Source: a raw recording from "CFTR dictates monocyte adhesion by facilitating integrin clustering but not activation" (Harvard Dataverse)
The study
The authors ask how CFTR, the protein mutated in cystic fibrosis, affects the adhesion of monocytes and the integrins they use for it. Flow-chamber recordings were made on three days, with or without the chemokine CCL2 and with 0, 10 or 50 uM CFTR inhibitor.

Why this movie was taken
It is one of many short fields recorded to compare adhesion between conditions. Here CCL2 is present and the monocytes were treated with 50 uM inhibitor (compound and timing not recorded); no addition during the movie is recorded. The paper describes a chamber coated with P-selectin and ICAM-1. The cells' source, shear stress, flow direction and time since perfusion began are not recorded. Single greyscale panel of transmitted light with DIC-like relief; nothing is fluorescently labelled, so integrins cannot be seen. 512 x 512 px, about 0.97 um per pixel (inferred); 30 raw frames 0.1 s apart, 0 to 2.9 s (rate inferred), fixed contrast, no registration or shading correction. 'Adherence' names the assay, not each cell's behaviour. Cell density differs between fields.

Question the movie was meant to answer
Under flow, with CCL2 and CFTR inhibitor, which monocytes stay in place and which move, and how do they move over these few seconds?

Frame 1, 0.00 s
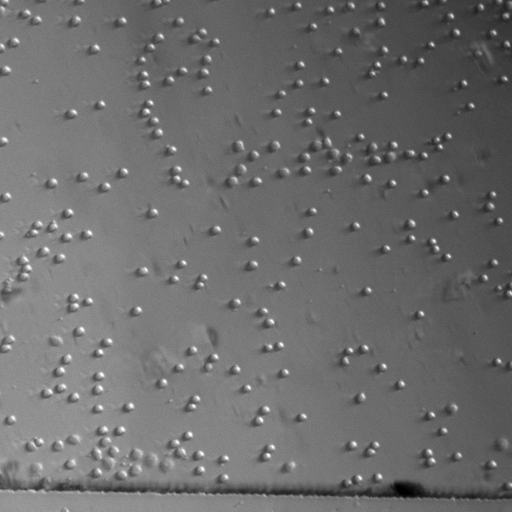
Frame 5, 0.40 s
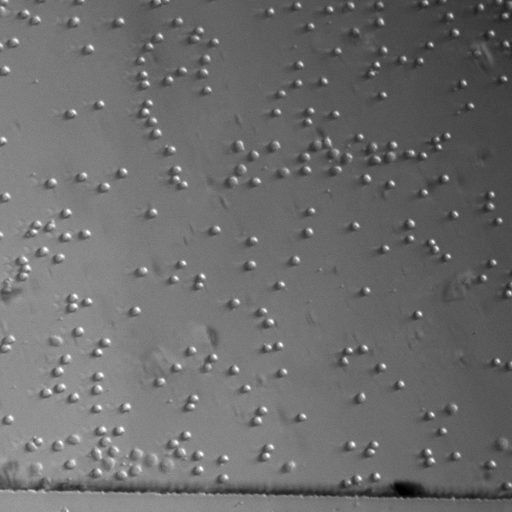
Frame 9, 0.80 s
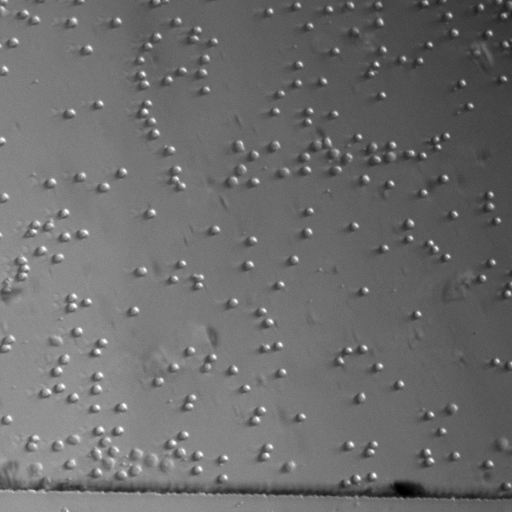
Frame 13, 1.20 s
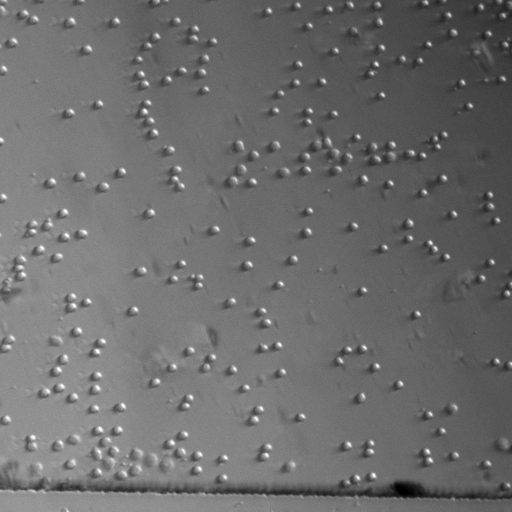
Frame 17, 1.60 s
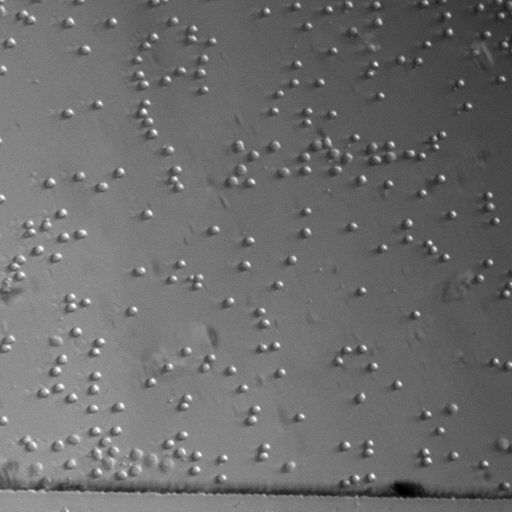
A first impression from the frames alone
A small flow-borne body stops at one monocyte, moves to its downstream side, then hops to the downstream side of the next. The body lets go near the upstream border by 0.1 s, reaches the upper cell of the pair at about 0.3 s, and sits on its downstream side by about 1.0 s. It is gone from there at 2.1 s and a matching body is beside the next monocyte at 2.2 s, where it stays to the end. A purely passive particle near the wall would usually be swept on, so repeated stops suggest stickiness or trapping in the wake. In other work, platelets bind leukocytes through P-selectin and PSGL-1. A platelet or fragment moving between monocytes is speculative, and identity across the hop is inferred.

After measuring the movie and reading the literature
Small drifting body stops at successive monocytes
In one 3-second flow movie, one unlabelled small body left the side of a monocyte, flew about 0.3 mm, stayed beside a second monocyte for almost two seconds, and then a matching body appeared on the sheltered side of the next one.

What would decide the mechanism could not be run: no label, beads, blocking antibody or faster imaging exists. What follows is one event in one movie of six.

The event is real. In frame 1 a small bright body rests just downstream of two monocytes at the right border. It vanishes in frame 2, and frames 2, 3 and 4 carry motion-blur streaks that join end to end and finish at the upper cell of the mid-field pair. Each stretch exceeds every other frame in its corridor. The body flew about 290 um at roughly 1.1 mm/s, given the inferred scale and rate. This links release to first stop more firmly than the first reader could.

It then slides along the upper cell and rests directly downstream, 8.9 um from the cell's bright centre, until frame 21. In frame 22 it has gone and the gap toward the next monocyte shows a dark trace, of a strength met in 0 of 1,828 blank boxes and 24 of 5,348 boxes near cells. From frame 23 a similar-sized body sits beside that next monocyte and swings toward its downstream pole, reaching the same 9.1 px distance. Contrast is halved, and one downstream corridor is at its maximum, 1.75, in frame 22. Yet a real streak pasted there reads at least 2.75, and no incoming streak appears. I put one identity at about 85%.

Why it stops is unsettled. The long hold and abrupt release favour weak adhesion (about 60%), but low drag behind a cell fits the positions too. Tumour cells are caught downstream of adherent neutrophils, with reduced drag proposed as a contributor (PMC3281875). Stopping is not general: of five linked slow streaks in six movies only this one ended at a cell, and a neighbour crossed the same field past a monocyte without stopping.

A platelet is possible: platelets prefer monocytes (PMC6178087) and have been reported to pass from a monocyte's rear to endothelium (PMC4673595). Debris or a fragment would look the same.

The movie is raw single frames, without projection or averaging. Excerpting matters: three seconds hide earlier history and the end of the second stop, and depth is not resolved, so apparent contact could be overlap. Difference images were mine; body and stops are visible in raw frames.

None of the five other fields showed a clear second case, though dense fields were not searched exhaustively. Nothing ties the event to CFTR. The record does not mention it; the paper could not be opened. What remains new is one small body's apparent move from one monocyte to the next.

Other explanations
1. Shelter or low drag with no bond, about 35%. For: downstream positions, drift toward the flow axis, and it began downstream of cells; 4 of 5 linked slow streaks did not stop. Against: long hold and abrupt release. Untested without beads.

2. Two different bodies at the hop, about 15%. For: halved contrast; corridor x 90-150 at its 30-frame maximum (1.75) in frame 22. Against: gap trace in frame 22; neither an incoming streak nor an outgoing one of the strength that the injection control shows would be detected.

3. Bleb, tether tip or fragment from the upper monocyte, under 5% for the first stop. For: the body seems to emerge from that cell in frames 5-9. Against: the streak chain runs into that cell in frames 2-4.

4. Attachment to a patch of coating or dirt beside the cell, about 10%. For: sticky coating, visible debris. Against: same final distance and direction from a cell in 2 of 2 rests.

5. Image artefact, under 2%: steady walls, no repeated frames, streaks seen in single raw frames.

Rivals 1-4 concern different steps and do not sum to one.

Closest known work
NEAREST, PMC3281875 (opened in passages): moving tumour cells tend to be captured on the downstream side of an adherent neutrophil, not upstream or lateral; reduced drag in a touching pair is proposed as a contributor. Same: arrest downstream of an adherent leukocyte. Differs: large tumour cells, single arrest. Left as new: only that one small body stops and apparently moves on to the next cell.

PMC4673595 (review, passages): cites Van Gils et al.; platelets on monocytes moved to the monocyte's rear, then detached and adhered to an endothelial cell during diapedesis. Same: a small partner goes to one pole and is handed on. Differs: identified platelets, endothelium as receiver, during transmigration.

PMC6178087 (review, passages): platelets preferentially bind monocytes via P-selectin and PSGL-1, and interact transiently with Kupffer cells. Same: plausible partners. Differs: no hop between monocytes described in the passages read.

PMC4928115 (abstract only): tether breakage makes rolling neutrophils microjump. The moving object there is the cell.

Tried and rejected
A bright spot near (271,285) in frame 1 was considered as a nearer source; it fades by frame 3 but no flight from it was found, and the chain from (499,287) explains the arrival.

In the first corridor test, frames 1-2 also read high (1.5-1.75 at x 215-265). Its reference frames contained the flight itself; with clean references those values are 1.5 and 1.67, within the spread of other frames (up to 1.75), against 2.84 in frame 4.

The clean-reference background in corridor x 20-80 is itself high (up to 2.29), so only streaks as strong as the first flight (injected: 2.5-4.1) would be noticed there; a fainter departing body could be missed.

The step-change detector mostly returned rolling and jerking monocytes. The chain finder broke the main flight into two parallel edges and linked few streaks, so 1 of 5 is a rough count. No comparison by inhibitor or CCL2 was made with one event.

